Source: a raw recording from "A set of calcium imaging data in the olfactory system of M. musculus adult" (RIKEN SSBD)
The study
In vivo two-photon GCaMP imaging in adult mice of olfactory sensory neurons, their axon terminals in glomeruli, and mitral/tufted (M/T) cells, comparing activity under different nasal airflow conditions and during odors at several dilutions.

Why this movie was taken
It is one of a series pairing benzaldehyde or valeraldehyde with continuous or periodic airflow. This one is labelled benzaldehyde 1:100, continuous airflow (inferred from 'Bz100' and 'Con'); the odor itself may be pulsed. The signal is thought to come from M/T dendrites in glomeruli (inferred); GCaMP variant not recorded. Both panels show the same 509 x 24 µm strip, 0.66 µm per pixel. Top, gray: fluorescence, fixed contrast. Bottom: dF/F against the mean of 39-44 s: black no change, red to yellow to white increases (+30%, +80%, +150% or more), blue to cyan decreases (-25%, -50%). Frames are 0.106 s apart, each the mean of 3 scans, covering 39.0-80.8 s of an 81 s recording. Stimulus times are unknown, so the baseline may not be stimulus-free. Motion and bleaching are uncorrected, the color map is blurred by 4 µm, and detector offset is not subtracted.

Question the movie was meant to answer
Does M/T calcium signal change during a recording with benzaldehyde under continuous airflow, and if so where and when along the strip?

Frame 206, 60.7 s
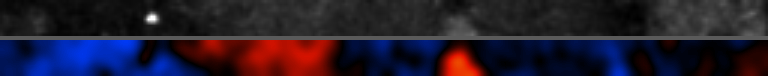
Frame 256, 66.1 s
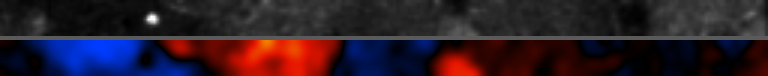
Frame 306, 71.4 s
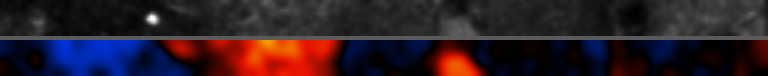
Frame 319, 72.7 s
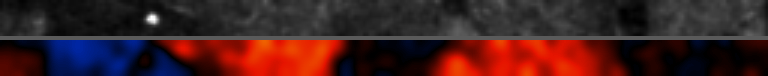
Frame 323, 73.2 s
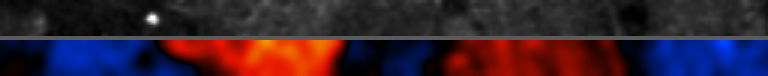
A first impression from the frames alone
A single strong volley turns into a suppression of more than 20 s while the neighbouring glomerulus keeps bursting. Seen: the first territory reaches about 80-120% at 54.6 s, misses every later pulse, crosses below its mean by about 55.9 s, stays about 15-17% down and recovers only near 76-80 s. Earlier comparison: the repeat benzaldehyde recording shows the same, but with valeraldehyde this territory pulses throughout. The deficit stays flat while the second territory swings between about 10% and 45%, and begins to lift while the second is still active, so simple moment-to-moment lateral inhibition is a poor fit. Inference: receptor block or desensitization of its axons by benzaldehyde (an odor acting first as agonist, then removing tonic, possibly airflow-driven firing), depolarization block, or long presynaptic GABA-B inhibition. The change from agonist to silencer in one glomerulus is the unusual part.

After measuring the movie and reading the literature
One odor burst, then a long glomerular silence
In one small region of a mouse's smell-processing center, benzaldehyde triggered a single strong response followed by about 20 seconds or more of low signal in four of four recordings, and in the two with rhythmic airflow the region also stopped following the airflow while some neighbours kept doing so.

The cause is untested: no movie here images sensory axons or glutamate, and no second odor is given during the suppression. What is seen is clear. In this recording the first M/T territory fires once at 54.7 s, falls below baseline at 55.85 s and stays there past 76 s, nearing baseline by 80.8 s. The same sequence occurs in 4 of 4 benzaldehyde movies and 0 of 2 valeraldehyde movies, where the territory pulses throughout the odor and then dips briefly by about 20%. Noise patterns show that movies 72 and 73 are separate recordings. All seem to come from one field, and the valeraldehyde images may lie at a somewhat different plane.

The depth depends on the display scale. Against a dark vessel in the same strip, 85-95% of the territory's excess brightness is gone across the four benzaldehyde movies. The first reader's 15-17% belongs to the color map, which keeps the detector offset. 'Misses every later pulse' is slightly too strong: a residue of 0.028 at 1.66 Hz, above noise but 4% of the neighbour's, could be real or scattered light. Averaging, blur and excerpting could not create an odor-specific loss in one territory, though the unseen first 39 s could hide an earlier stimulus.

The most useful test is in the two periodic-flow movies. Before odor the territory follows the airflow at an amplitude of 0.18; afterwards the rhythm is below the noise level in 2 of 2, while the second and right-hand territories still follow, the second less strongly relative to its raised brightness. A third territory loses over 90% of its following, so the effect is not unique. The territory recovers in 2 of 2 continuous-flow movies and in 0 of 2 periodic-flow ones.

I favour reduced sensory drive after overstimulation (about 50%). Published imaging finds that M/T suppression usually accompanies reduced glutamate and that adaptation grows with concentration. Measurements against it: the territory is not uniquely early, the third territory is also depressed, and flow-dependent recovery is not predicted by simple adaptation. Long inhibition inside the bulb keeps about 30%; the absence of zero-lag coupling to the neighbour is a weak test because the suppressed territory is dim. Agonist followed by receptor block (about 10%) is possible but not needed.

The probable source paper could not be opened, and its Figure 8 or S8 may plot these traces. The nearest paper opened, PMC8059884, reports adapting and suppressive glomerular responses. Left as new is the long loss of basal and airflow-locked signal after one burst, in one territory of one field.

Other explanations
1. Long inhibition inside the bulb (presynaptic GABA-B or sustained lateral inhibition): about 30%. For: T2 or other territories stay elevated; T3 is also depressed in periodic flow (-24 to -26%) and loses over 90% of its following. Against: no T1-T2 coupling at zero lag in 4 of 4 Bz movies (-0.03 to 0.05), extreme |r| 0.14-0.26 at lags to 1 s; but T1 is dim, so this test is weak and cannot exclude sustained inhibition. In 72 and 73 T1 recovers while T2 is high.
2. Agonist first, then receptor antagonist or inverse agonist: about 10%. OSN antagonism exists (PMC7335155), but adaptation needs one action only.
3. Postsynaptic M/T effect: about 7%. Sustained depolarization should keep calcium up (inference); the 72.7 s response shows residual excitability in 2 of 4 movies.
4. Optical: about 3%. See tried_and_rejected.

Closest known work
Nearest opened: PMC8059884 (passages), glutamate and calcium on M/T dendrites. Same: adapting and suppressive glomerular responses, stronger adaptation at higher concentration. Left as new: a burst followed by about 20 s or more below baseline with loss of airflow following in the same glomerulus, not found in the passages read.
PMC4585128 (passages): M/T-layer habituation after 30 s odor, peripheral in origin. Differs: later odor responses, not basal signal.
PMC13116878 (passages): basal glomerular activity partly from airflow-evoked OSN spiking. Differs: not odor-triggered.
PMC7335155 (passages): OSN antagonism in mixtures. Differs: mixtures, sensory neurons.
PMC5890244 (abstract only): sister M/T cells with excitation and inhibition. Differs: single cells.
PMC3610170: opened, no match for search terms. PMC7443284: not in the collection.

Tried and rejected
Corrections to my first report: I used 0.22 µm per display pixel; it is 0.66. T1 is not uniquely early. T3's following is reduced by over 90% but remains above noise (0.009-0.012, noise 0.004-0.006), so 'lost' was too strong. I had called misses complete; a small residue is present.
Motion or defocus: spot x and landmarks at 61-72 s shift by up to 1.3 px (0.9 µm), unlikely to darken a 60 µm territory sharply. Weak points: the right edge shifts 1.7-2.5 px at 78-80.8 s in 72 and 73 and up to 10 px in 76 and 77, possibly from T5 dimming, so T5 after 73 s is not used as evidence. Vessel brightness is steady in Bz at 61-72 s but falls in Val. Bz and Val mean images correlate at 0.38-0.90, so the focal plane may differ and T1 may not be exactly the same tissue.
Bleaching: pre-odor T1 slope -0.003 to +0.0013 per s in the Bz movies, with later recovery in 2 of 4.
Processing: 3-scan averaging, gamma and blur cannot make a 20 s odor-specific loss or remove 1.66 Hz from one territory only; T1 dims toward the display floor but zero-valued pixels are at most 0.1%. The offset choice changes the percentage, not the sign. The excerpt omits 0-39 s, so earlier odor or drift in the baseline cannot be excluded.
Not runnable: axon or glutamate imaging, drug block, odor challenge during suppression, other animals.

